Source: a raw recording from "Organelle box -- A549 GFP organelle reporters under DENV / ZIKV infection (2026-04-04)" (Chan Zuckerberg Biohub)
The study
Live A549 human lung adenocarcinoma cells, each well carrying one GFP-tagged organelle marker, were filmed uninfected, with Dengue virus or with Zika virus, generally one well per condition. The collection allows organelles to be compared across these conditions over time.

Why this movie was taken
It is one of nine fields from the Zika well (D6) of the PEX3 line; Dengue (D5) and uninfected (D4) fields share its layout and fixed contrast. Left panel: GFP-PEX3, a peroxisome marker, as a maximum projection that may not span the whole cell depth, shown with gamma 0.7; the brightest parts can saturate. Right panel: label-free phase of the same field, one plane, reconstructed from brightfield. Spinning-disk confocal, 0.352 µm per pixel. Five frames, at 0, 6, 12, 18 and 24 h after the first; filming began a few hours after virus was added, exact delay and dose not given. No channel reports which cells are infected. Cells can move, divide or detach unseen between frames. Bleaching, drift and focus are uncorrected. Fields of one well may overlap and are not independent replicates. The field was not chosen for what it shows and may be uneventful.

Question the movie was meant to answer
Do the amount, brightness or distribution of the PEX3 signal, or the shape and number of the cells, change over 24 h in the Zika well, or stay the same?

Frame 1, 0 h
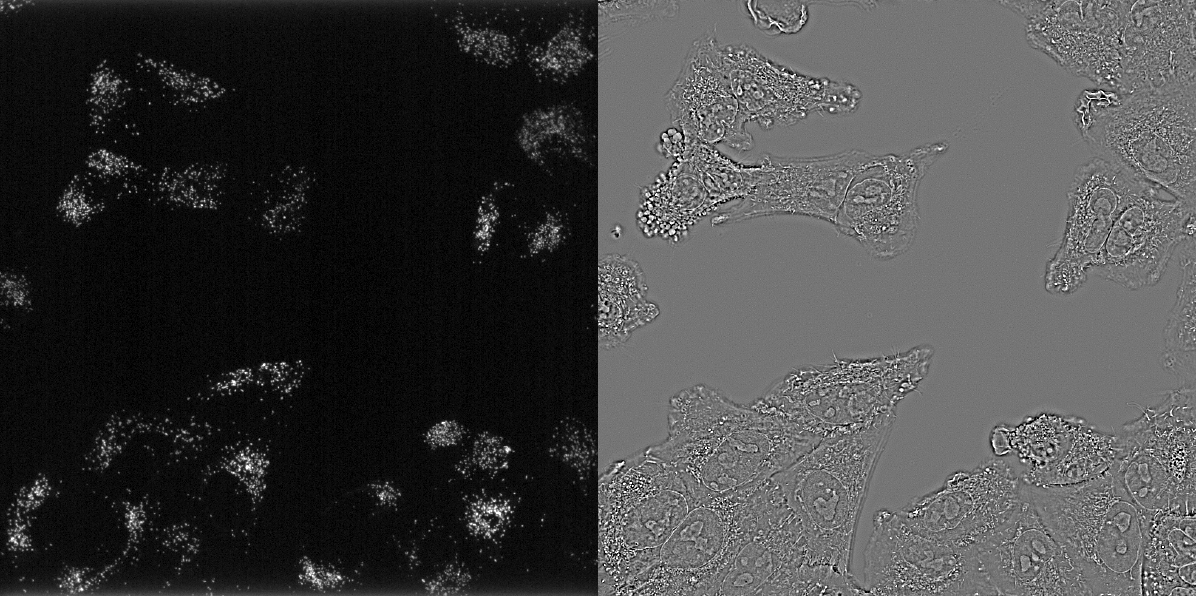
These A549 lung epithelial cells carry GFP on PEX3, a peroxisomal membrane protein that docks the chaperone PEX19 so that other membrane proteins can be inserted. Peroxisomes break down very-long-chain fatty acids, handle hydrogen peroxide and host some of the MAVS that triggers antiviral signalling. Other work reports that flavivirus capsid binds PEX19 and that Zika can deplete peroxisomes, so the experiment asks whether this population thins, dims or redistributes as infection proceeds.

At this start, a few hours after virus was added, the peroxisomes look plentiful: PEX3 marks many separate puncta through the cytoplasm, densest beside the nucleus and sparser toward the edges, as expected for organelles held and moved along microtubules. Neighbouring cells differ in brightness and crowding; one has a hazier crescent bordering its nucleus, perhaps from different expression, thickness or focus.

Most cells are flat and well attached, with clear nuclei and nucleoli, in islands separated by open substrate they could still spread or divide into. A few are already stressed or poorly attached, including one covered in rounded, bleb-like bodies at the end of a small chain. Without an infection marker, neither this nor the PEX3 variation can be assigned to Zika.

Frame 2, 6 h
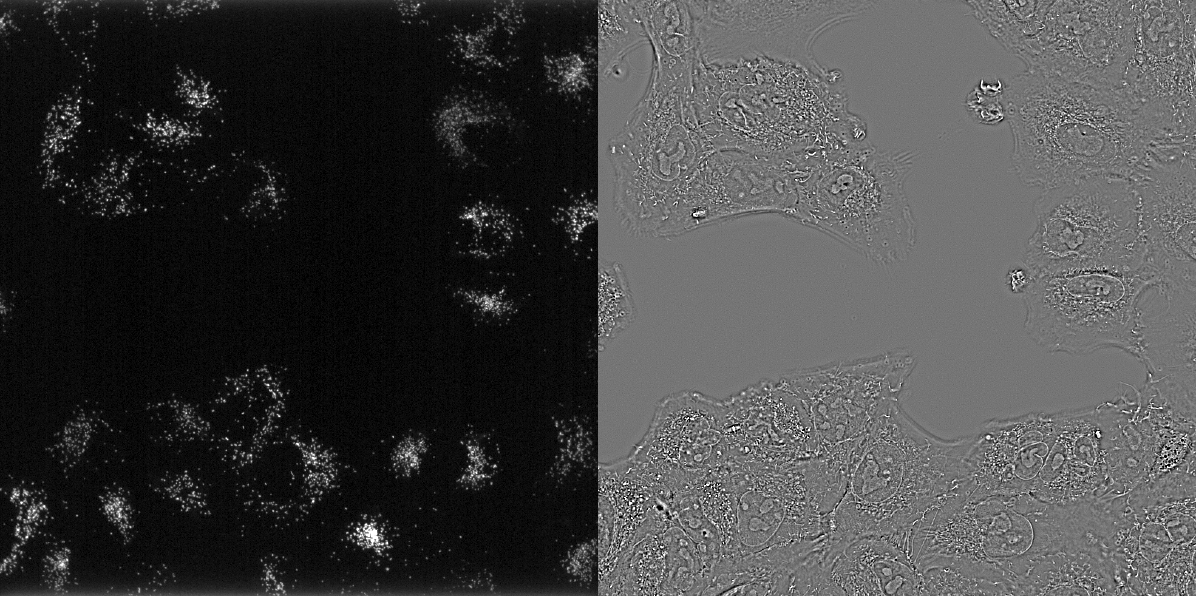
The A549 cells have spread and moved into the open substrate, which argues against widespread toxicity by 6 h. They now cover about 71% of the field, up from 59%. The upper cells, a pair and a short chain before, now form a broad island with flat lamellae and a smooth concave edge, probably an actin cable under tension. Cells of the right-hand column have advanced into the gap, and the lower cells make a more continuous sheet. The heavily blebbed cell is no longer recognisable; it may have respread or detached.

Peroxisomes are still plentiful, separate puncta with no general dimming, and the signal per area of cells is little changed, so PEX3 gives no sign of depletion yet. Their arrangement changes with cell shape: some cells show open rings or arcs around the nucleus, while one lower cell holds a dense, bright cluster, perhaps gathered near the microtubule-organising centre or in a thicker region.

The hazy crescent persists in what appears to be the same cell after it moved, making a passing focus error less likely and a cell-specific difference, such as PEX3 expression or targeting, more plausible.

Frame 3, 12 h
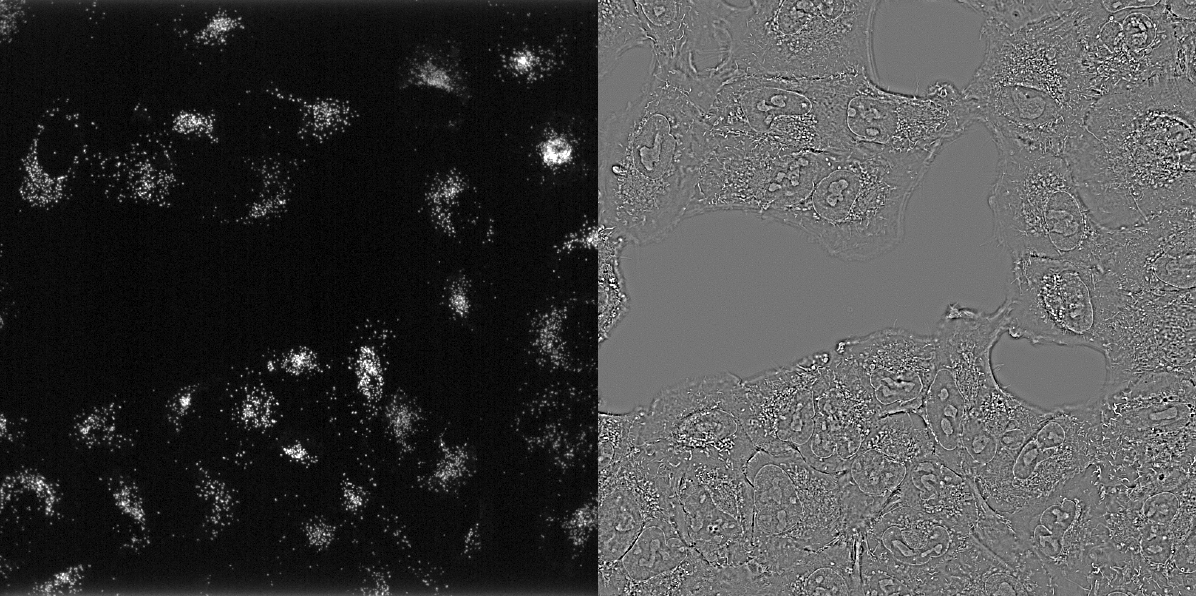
The A549 cells are still spreading and joining into one epithelial sheet, so the population shows no Zika-type collapse by 12 h. The upper island now touches the right-hand column, and the lower sheet has met it too, pinching off a smooth-edged hole. The smooth margins suggest contractile actin, with lamellae also advancing. The lower sheet is more crowded, through division, migration or both; no division is caught.

PEX3 still marks abundant puncta, arguing against widespread peroxisome loss, but more cells now hold them in compact groups beside the nucleus: dense patches number about 14, against 5 at 6 h. In one right-hand cell they pack into a very bright ring with a small dim centre, perhaps around the microtubule-organising centre. Crowding is a weaker explanation than it looks, because three uninfected fields fill in similarly without a comparable rise in tight packing. Flaviviruses concentrate ER beside the nucleus [PMC10754076], so infection could draw peroxisomes in too, but no marker shows that here and wells may differ anyway. The earlier bright lower cluster is no longer evident, so it dispersed or its cell moved.

The hazy cell keeps its fine, diffuse signal, now a cap on one side of its nucleus, supporting a lasting cell-specific difference.

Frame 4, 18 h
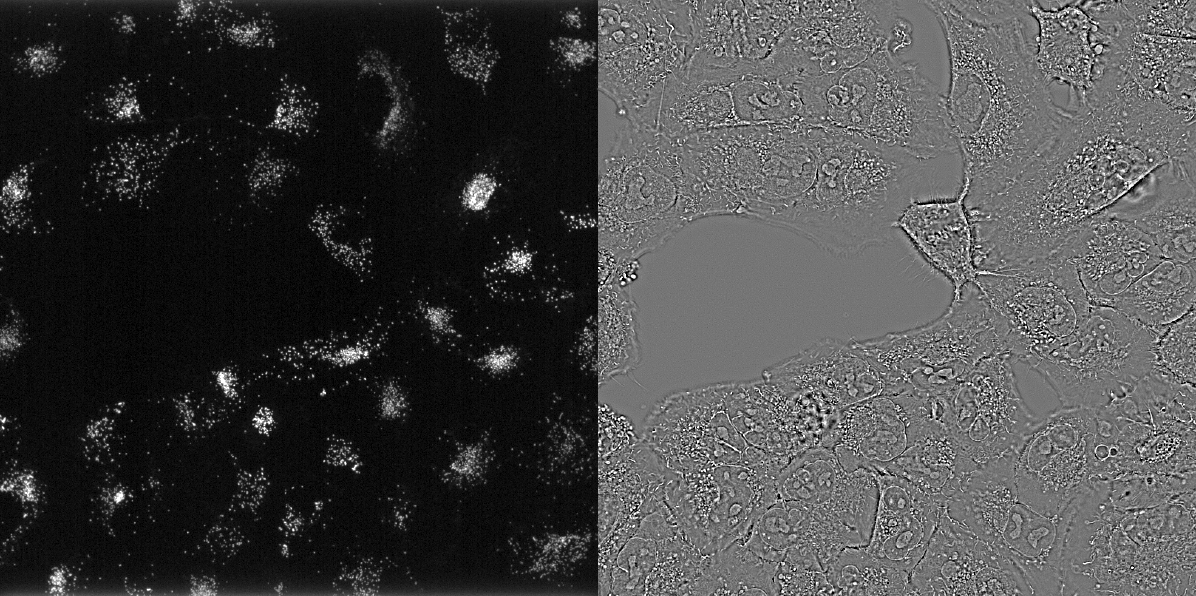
The A549 sheet is still closing its gaps, but a few cells now pull in, the first hint of stress since the start. The pinched-off hole has shrunk to a sliver and the upper hole has narrowed, so most cells still spread and crawl. At the junction between the upper island and right-hand column, however, one cell has contracted into an angular body tethered by thin strands, and another near the top is similarly shrunken. Actomyosin pulling, weakened adhesion or early Zika damage could each explain this. In the lower sheet, a dark, vesicle-filled body may be a dying cell or remnant.

Both contracted cells keep many separate PEX3 puncta, so their shape change does not require peroxisome loss. What is probably the earlier ring cell now packs its peroxisomes into a bright oval with its centre largely filled, although the cell itself remains broad, so rounding up cannot explain this clustering. Other cells keep scattered puncta. The hazy signal now stretches along its elongated cell's nucleus.

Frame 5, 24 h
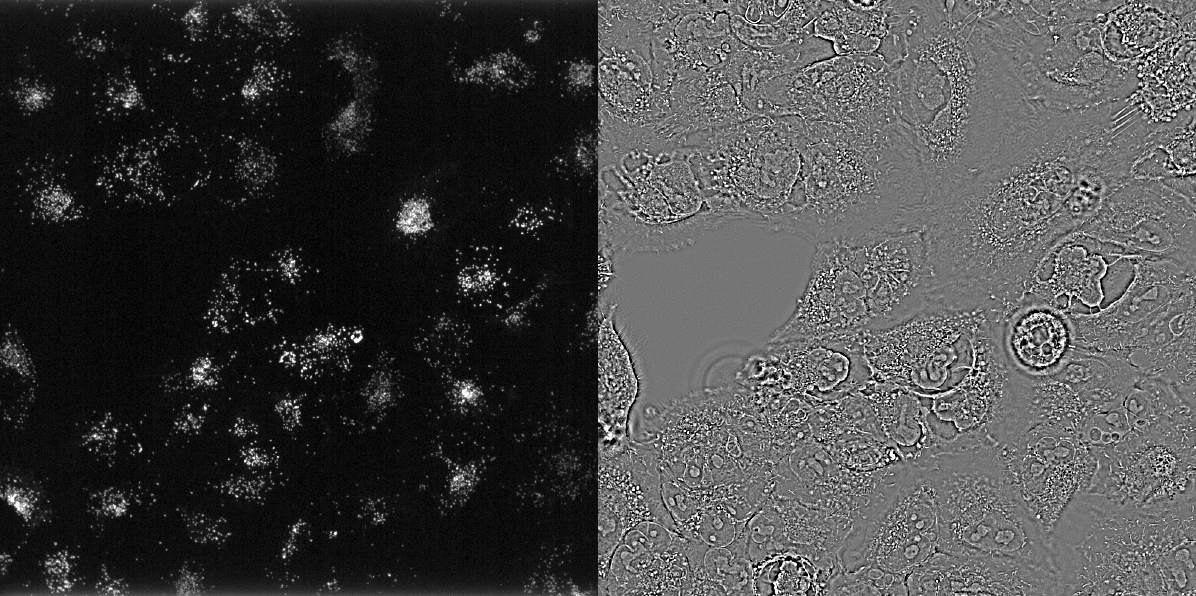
The A549 sheet has nearly sealed while more individual cells pull in or swell. The two small holes have closed and the large one is little over half its 18 h area, as a flat pair of cells fills its right end, about where the tethered cell stood. They may be that cell respread, perhaps after dividing, which would make its contraction reversible, or neighbours that moved in.

Several cells now show smooth-walled clear chambers beside or around drawn-in, lobed, granular bodies. The clearest, on the right, has a chamber about 15 µm long, crossed by fine threads. These may be swollen vacuoles, spaces left by retraction, or one cell enclosed by another. Similar chambers appear at 24 h in two other Zika fields but not in three uninfected ones. Zika causes vacuoles in neural progenitors [PMC9555206], so a link is plausible but unproven without an infection marker or replicate wells. A nearby cell has rounded up completely, with dim PEX3 puncta spread through it; mitosis or death could explain it, and uninfected fields also contain round cells.

PEX3 puncta remain abundant, so 24 h brings no obvious population-wide peroxisome loss. The bright cluster persists in its still-broad cell, slightly looser. Near one chamber, PEX3 outlines two small rings about 4 µm across, perhaps peroxisomes packed around vacuoles or engulfed material. The hazy cell keeps its fine signal, now in two patches toward opposite ends of its nucleus.

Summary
PEX3 sits in the peroxisomal membrane and helps insert other membrane proteins, so its puncta show where these A549 cells keep their peroxisomes. At 0 h the cells formed separate islands with many scattered puncta, densest near nuclei. By 6 h they had spread into the open substrate, and by 12 h the islands had joined around smooth-edged holes; by 24 h only the large hole was clearly open. Cells covered about 59% of the field at 0 h and 94% at 24 h, through spreading and also division, immigration or both. Peroxisomes stayed abundant but were arranged differently from cell to cell. From 12 h more cells gathered them tightly beside the nucleus, and one probably kept a very bright cluster from 12 to 24 h, first ring-like and then filled. Stress-like shapes were present at 0 h in a few cells, including a heavily blebbed one. Angular, contracted cells appeared at 18 h; at 24 h several cells showed clear chambers around or beside drawn-in bodies, and one had fully rounded. Most cells remained attached, so the sheet kept closing while individual cells changed.

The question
The movie answers partly. PEX3 shows no population-wide loss: both detected puncta and total signal rise as cells fill the field, and per area of cells they stay within about 10%. Saturation, gamma, bleaching and focus still prevent a firm judgement of amount. Distribution does change: the share of signal in the densest patches rises from about 3% at 0 h to 16 to 20% at 12 and 18 h, then falls to 11% at 24 h. Three uninfected fields stay below 10% while filling in similarly, so crowding alone explains this poorly; of two other Zika fields, one shows a clear rise and one a weak one. Cell coverage, and apparently cell number, rises in infected and uninfected wells alike. Shape changes both ways: general spreading by 6 and 12 h, then contraction, chambers or rounding in a minority at 18 and 24 h. Chambers recur in the other Zika fields at 24 h but not in the uninfected ones, whereas contracted and rounded cells occur in both. The movie cannot say that Zika caused these changes, because infected cells are unmarked and each condition is one well. Replicate wells and infection staining are needed.

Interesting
1. One broad cell probably keeps its peroxisomes tightly clustered for 12 h. They may collect at the microtubule-organising centre or around a viral replication zone; flaviviruses gather ER beside the nucleus [PMC10754076]. The clustering is clear, the cell's identity fairly sure and the cause unknown. Frequent imaging, then staining for centrosome, microtubules and Zika double-stranded RNA or NS3, compared with uninfected cells, would test this.

2. One cell keeps fine, hazy PEX3 signal from 0 to 24 h while it moves and changes shape. It may carry many tiny peroxisomes or send PEX3 to another membrane, such as ER or mitochondria. An uninfected field also holds a cell with diffuse signal, so Zika is not needed for diffuse PEX3. I am fairly sure the difference lasts, but not why. Super-resolution imaging with PMP70, catalase, ER and mitochondrial markers would separate these.

3. Clear chambers and two small PEX3 rings appear at 24 h, close together in one group of cells. Peroxisomes may surround vacuoles or engulfed debris, or be undergoing pexophagy. The chambers are clear, but their nature and any link to the rings are uncertain, from one frame. Z-stacks with a membrane dye, LC3 and LAMP1 would show what both enclose, and infection staining whether they mark infected cells.

